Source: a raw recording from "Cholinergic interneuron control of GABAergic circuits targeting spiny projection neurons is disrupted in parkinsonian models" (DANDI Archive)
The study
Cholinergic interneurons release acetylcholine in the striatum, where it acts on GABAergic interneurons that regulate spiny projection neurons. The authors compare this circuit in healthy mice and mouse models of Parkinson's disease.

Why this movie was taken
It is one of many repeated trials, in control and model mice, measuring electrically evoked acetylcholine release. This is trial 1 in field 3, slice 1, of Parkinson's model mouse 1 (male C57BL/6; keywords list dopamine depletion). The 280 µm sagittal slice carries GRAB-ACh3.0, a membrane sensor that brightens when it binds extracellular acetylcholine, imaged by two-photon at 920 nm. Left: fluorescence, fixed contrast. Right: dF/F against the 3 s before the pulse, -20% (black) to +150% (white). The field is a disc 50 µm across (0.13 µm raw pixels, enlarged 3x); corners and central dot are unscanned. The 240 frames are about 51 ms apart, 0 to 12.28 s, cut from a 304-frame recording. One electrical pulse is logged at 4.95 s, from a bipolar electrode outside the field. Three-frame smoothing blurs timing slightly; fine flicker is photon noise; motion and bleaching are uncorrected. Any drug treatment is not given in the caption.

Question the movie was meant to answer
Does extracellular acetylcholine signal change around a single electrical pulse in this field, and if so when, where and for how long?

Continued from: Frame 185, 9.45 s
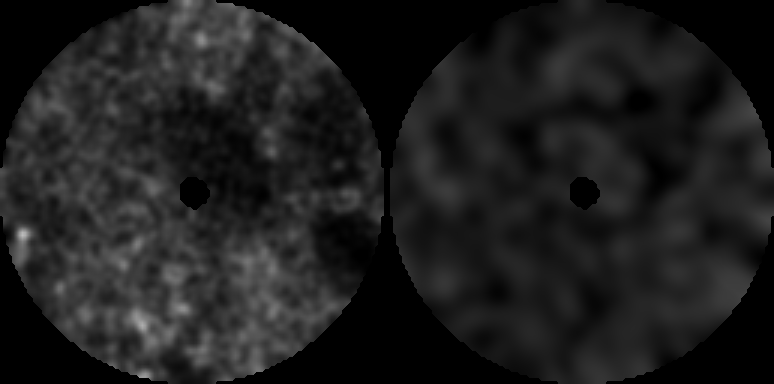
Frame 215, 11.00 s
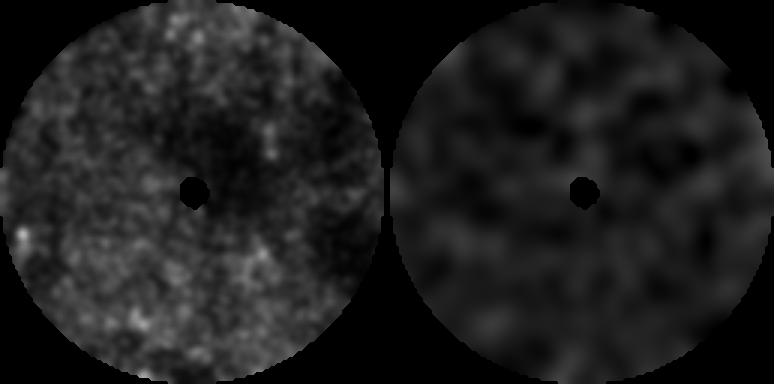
Extracellular acetylcholine remains at its resting level 6 s after the pulse, and the cholinergic axons have produced no further field-wide release. Most sensor-bearing membrane averages about 2% below zero dF/F. The small offset has crept downward over the last few seconds and shows no recovery, as slow bleaching of the sensor would produce; control and model fields in this study drift the same way. A fall in acetylcholine tone is therefore not needed to explain it, though it cannot be excluded.

A compact patch at the edge of the central sensor-poor area reaches very roughly 40% at 10.74 s, but is absent a quarter-second before and nearly gone a quarter-second after. A brief release from one or a few varicosities could look like this, yet it lies where photons are few, beside the unscanned centre, and resembles earlier patches that did not last, so noise is at least as likely.

The small ring is clear at 10.74 s and softer by 11.00 s without moving, which is within photon noise and need not mean that the cell process it outlines has changed.

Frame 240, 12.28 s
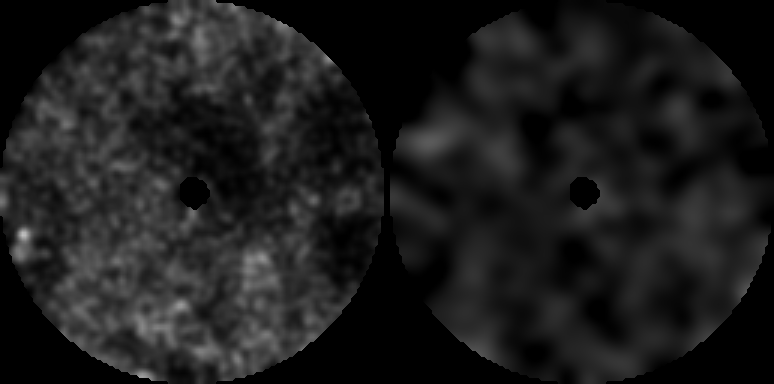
Extracellular acetylcholine remains at its resting level to the end of the movie, 7.3 s after the pulse, with no further field-wide release from the cholinergic axons. Sensor-bearing membrane averages 2-3% below zero dF/F, in line with slow bleaching. A patch near the rim reaches very roughly 30-40% at 12.28 s but is absent at 12.07 s. Mottling is stronger across this whole last frame, perhaps because fewer frames are averaged at the end, so noise is likelier than local release.

In this trial, one pulse therefore evoked a single synchronized acetylcholine rise throughout the neuropil, smaller in the sensor-poor areas. It peaked within about 90 ms, halved by about 340 ms, had about 5% dF/F left at 1.4 s and was gone by roughly 2-2.5 s. Cholinergic axons can evidently still release together in this model mouse. The response was larger and slower to fade than in two control fields, but fields within the model group differ too and drug treatment is not stated, so whether dopamine loss changes this release, or the GABAergic inhibition downstream, needs the full set of mice and other measurements.

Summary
In striatum, cholinergic interneurons supply acetylcholine through dense axons; acetylcholinesterase removes it, while nicotinic and muscarinic receptors pass its effects to GABAergic interneurons and back to the axons. GRAB-ACh3.0 here reports only the extracellular acetylcholine. From 0 to 4.83 s the neuropil stayed near rest, with patches that look like noise and a fall of about 4% that is probably bleaching. Around the 4.95 s pulse, the axons released together: the sensor rose at 4.88 s (early because of smoothing), reached very roughly 75-90% dF/F in the strongest neuropil at 4.93 s, and peaked near 100-120% across most of the field at 5.04 s. Sensor-poor areas, probably somata or fibre bundles, rose by roughly 50-80% in fluorescence, more than the damped dF/F map suggests. The signal turned over by 5.09 s, halved by about 5.29 s, fell to 20-40% by 5.50 s and 0-20% by 5.91 s, and averaged about 5% at 6.37 s, reaching baseline by roughly 7-7.4 s. Acetylcholinesterase hydrolysis and sensor unbinding together probably shaped this decay, but control fields with the same sensor decay about twice as fast, so unbinding alone does not set it. No second field-wide release followed through 12.28 s.

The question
Yes, and this trial answers it clearly for the sensor signal. Acetylcholine signal rises across nearly all the neuropil at the pulse (4.88-5.04 s), less in sensor-poor areas and hardly at all in the compact bright spot. It peaks within about 90 ms, halves by 340 ms (5.29 s), is down to about a tenth of its peak by 0.96 s (5.91 s) and a twentieth by 1.4 s (6.37 s), and is gone by about 2-2.5 s. Quiet frames before 4.83 s and after 7.40 s bracket it, apart from slow drift. Exact onset is limited by smoothing, and the early centre-to-rim order is a scan-timing effect. The duration of free acetylcholine is only partly answered, because unbinding lengthens the signal. One trial cannot show an effect of dopamine loss or prove that action potentials drove the release.

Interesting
1. The rim caught up with the centre within about 100 ms (4.93-5.04 s), and other fields, control and model, show the same centre-first order at the same frames. Varicosities throughout the field probably released together, rather than acetylcholine spreading from one source. I am fairly confident. Faster line scans would confirm it, and tetrodotoxin would test whether axonal spikes are needed.

2. The decay kept a half-time near 220-280 ms until 5.65 s, then slowed to about 350 ms or more, leaving a small tail. In two control fields the sensor halved within about 130-160 ms of its peak, and in three other model recordings within 180-210 ms. Acetylcholine therefore probably lingered longer here. I am confident of the shape, but not the cause: slower hydrolysis, a larger release, partial sensor saturation or an unreported drug could each contribute. Acetylcholinesterase inhibition is known to lengthen this signal in striatal slices (PMC13449880); comparing matched peaks across mice, with drugs known, would help.

3. The compact bright spot hardly responded (clear at 5.24 s), although neuropil nearby responded strongly and the tissue did not measurably shift. Autofluorescent material or sensor trapped inside a cell could explain this. My confidence is moderate. Repeated trials, spectral imaging and saturating acetylcholine would test this: trapped sensor or autofluorescence should still respond weakly, whereas a local lack of release should not.

